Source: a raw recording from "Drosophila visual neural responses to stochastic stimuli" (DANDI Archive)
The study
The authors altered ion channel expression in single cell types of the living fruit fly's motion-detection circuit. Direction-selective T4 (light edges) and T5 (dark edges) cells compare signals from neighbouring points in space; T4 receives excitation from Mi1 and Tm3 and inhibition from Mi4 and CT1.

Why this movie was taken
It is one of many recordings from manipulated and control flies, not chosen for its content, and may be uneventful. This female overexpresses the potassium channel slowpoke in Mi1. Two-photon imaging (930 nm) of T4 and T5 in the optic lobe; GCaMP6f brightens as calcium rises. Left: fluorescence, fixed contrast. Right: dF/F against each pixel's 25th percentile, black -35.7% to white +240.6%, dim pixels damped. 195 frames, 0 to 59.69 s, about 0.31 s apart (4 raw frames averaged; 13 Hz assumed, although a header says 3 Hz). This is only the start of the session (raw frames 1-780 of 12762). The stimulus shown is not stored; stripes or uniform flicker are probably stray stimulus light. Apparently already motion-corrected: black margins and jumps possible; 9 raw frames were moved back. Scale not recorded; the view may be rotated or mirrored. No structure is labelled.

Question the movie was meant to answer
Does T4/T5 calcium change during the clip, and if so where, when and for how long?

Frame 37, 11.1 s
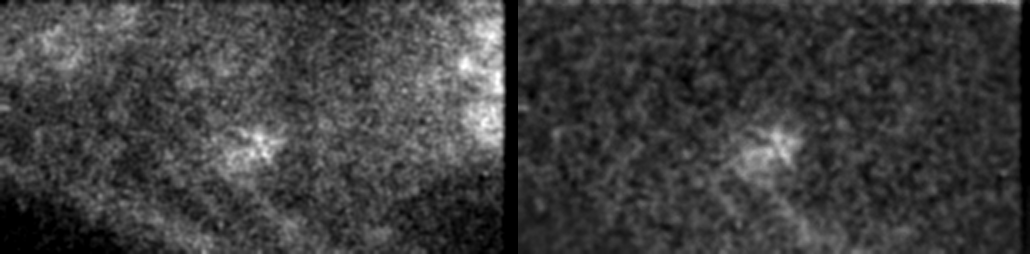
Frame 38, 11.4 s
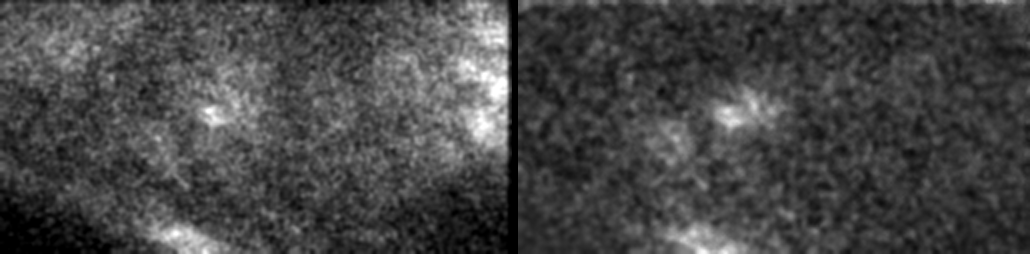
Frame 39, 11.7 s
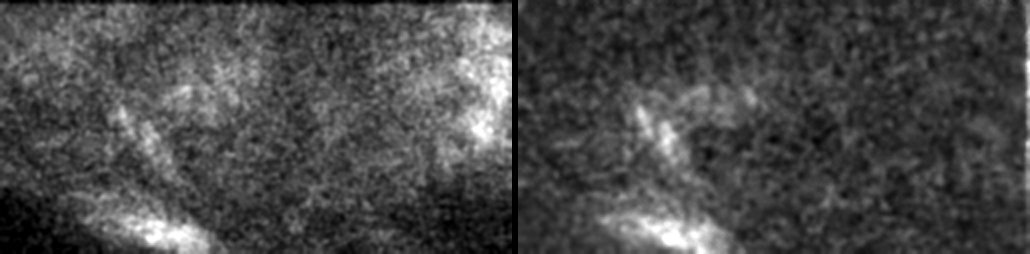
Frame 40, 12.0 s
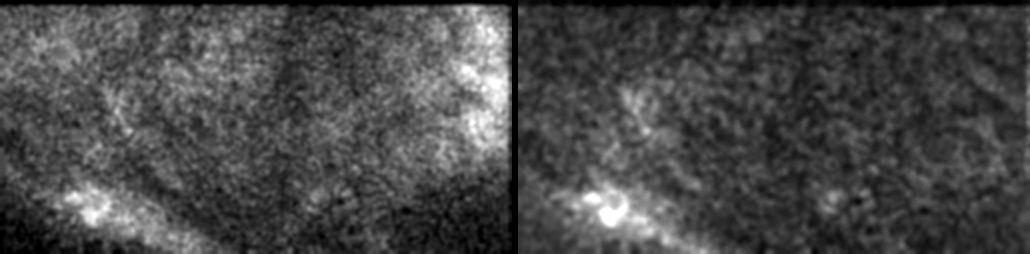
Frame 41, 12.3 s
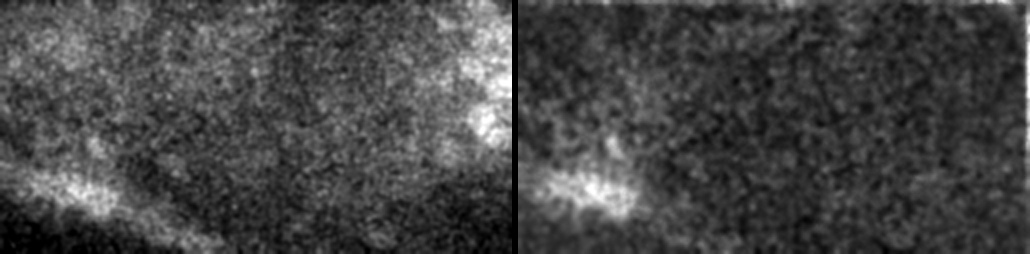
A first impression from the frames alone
Strong and weak episodes differ in which compartments take part, not only in size. Seen: the strong episodes (10.8, 32.9, 58.8 s) recruit the margin and sharply outlined thin neurites. The weak ones (22.2, 45.5 s) give mostly broad, patchy inner signals; the margin and long streaks are not clearly engaged, although the 23.7 s patch lies near inner sites used in strong episodes. Inference: a single pathway driven less hard should scale every zone, so the loss of the margin suggests a second cell class or layer. One option is that strong and weak are opposite edge polarities, with T4 and T5 weighted differently. Extra slowpoke in Mi1 should act on T4 rather than T5, so light edges could be the weak ones, but this is a guess. A detection threshold could also hide a scaled-down margin.

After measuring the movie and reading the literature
Weak bursts nearly spare one zone
In this one fly's motion-detection circuit, two weak bursts of activity nearly spare an edge zone that three strong bursts light brightly, probably because alternate visual stimuli drive two known cell types lying in different places, though the stimulus record needed to prove it is missing.

The tests that would settle the cause, a stimulus log, a T4-only or T5-only indicator, labelled neuropils and averaged repeats, cannot be run here. What follows separates what is seen from what is inferred.

Seen, in one fly: three strong and two weak bursts. In both strong-to-weak comparisons the margin falls far more than the rest: to 0.15 and 0.23 of its strong value, against 0.41 and 0.80 for the inner zone and 0.63 and 0.92 for the streak zone. Redrawing and resampling the zones 300 times, in delta-F free of baseline, keeps the margin intervals apart from the others. Without drawn zones, 11 of 11 blocks strong in bursts 1 and 3 are quiet in 2 and 4. A common linear scale does not fit. One part of the first reading fails: streaks still light in the weak bursts, clearly at frame 77 and faintly near 151. The margin also keeps a small residue in the first weak burst.

Seen, across flies: five of five others respond broadly at the same times, so a common stimulus sequence is running. Bursts are travelling waves; 1 and 2 run opposite to 3 and 4 in five of five by sign, though two late fits are poor. A strong and a weak burst thus share a sweep direction and differ in something else.

Inferred: that something is contrast polarity, driving T4 and T5 in turn (about 60%). T4 and T5 have dendrites in different neuropils and share the lobula plate. The best support is one fly of five, other3, where odd bursts light steep fibres (83, 82 degrees) and even bursts oblique ones (40, 43 degrees). Against it, the pixel-wise test is significant in one movie of six, is borderline in this one (p about 0.06) and negative in other4. Speed or contrast with a nonlinear margin is the main rival (about 20%).

Slowpoke is untested as a cause. Even bursts are weaker in two of three controls; the Mi1-driver control lacks this.

Processing: averaging four frames blurs sweeps but cannot favour one zone in alternate bursts. The excerpt holds only two weak bursts and cuts the fifth. A single plane decides which compartments are visible. Clipping, at most 1.1% of margin pixels and only in strong bursts, would understate the loss. Large shifts miss the bursts.

The source paper was not readable. The nearest opened paper, PMC5582866, already gives the polarity and anatomy rule; nothing new is established beyond it.

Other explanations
1. Same polarity at other speed or contrast, with an expansive (thresholded) margin: about 20%. For: needs only one class. Against: the margin is the strongest zone in strong episodes even in delta-F (0.48 against 0.20-0.21), and the other3 fibre switch (1 of 5) needs different fibres.
2. Different motion directions: about 10%. Against: the sweep pairing (main r2 0.58-0.90 over five episodes). For: the fit gives only a component in the image plane, and oblique or vertical motion, with other subtypes and layers, is possible.
3. Detection limit or noise: about 3%. Against: inner-like scaling predicts margin about 0.95 and 0.74; seen 0.34 and 0.22.
4. Motion, focus, bleaching or display: about 2%. Large shifts at frames 90-92 are outside episodes; margin recovers in ep5. Saturated pixels in the margin are 0.2%, 0.02% and 1.1% in eps 1, 3, 5 and none in eps 2 and 4, which would make the loss look smaller, not larger.
5. Other, including state or sequence adaptation: about 5%.
Slowpoke in Mi1 weakening T4 (the reader's guess; a possible contributor, not exclusive of the above): about 10%. Even/odd peak ratios: Mi1-slo 0.28, 0.54 (main); 0.71, 0.62; 0.40, 0.62. Controls 0.61, 0.30; 0.77, 0.29; 0.94, 1.01. They overlap, three flies a side; the best-matched control (Mi1 driver, other6) goes the way the guess predicts, the other two do not.

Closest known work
Nearest: PMC5582866 (passages opened). Same: T4 answers light increments with medulla dendrites, T5 dark decrements with lobula dendrites, both in lobula-plate layers by direction. Differs: known stimuli, no Mi1 manipulation. Left as new: nothing established; only an unlabelled example consistent with it. It cites Maisak et al. 2013 (not opened).
PMC6797552 (passages opened): T4 and T5 fibres take different courses in the second chiasm (T4 in bundles, T5 in sheets); fits two fibre courses; anatomy only.
PMC13211874 (opened): T4/T5 recordings begin with ON and OFF edges in four directions to pick ROIs; another laboratory, pseudorandom order.
PMC5047565 (passages opened): T4/T5 terminals map direction to layers; gratings, not polarity.
PMC5737883 (passages opened): ON/OFF wiring of T4/T5; other question.

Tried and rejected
Zone means without cross-selected ROIs were replaced by checks because peak noise inflates weak ratios. A first fibre-orientation run used an ambiguous axis convention and contradicted the images; a check recovers synthetic 45 and 80 deg lines. Orientation in the main movie was dropped (quiet frames give 43 deg), and in the other flies (fixed window, low coherence). Whole-map correlation does not isolate polarity. A weak event at frame 56 (16.9 s) lies outside shared times and is unexplained; the same frames are quiet in the three controls.

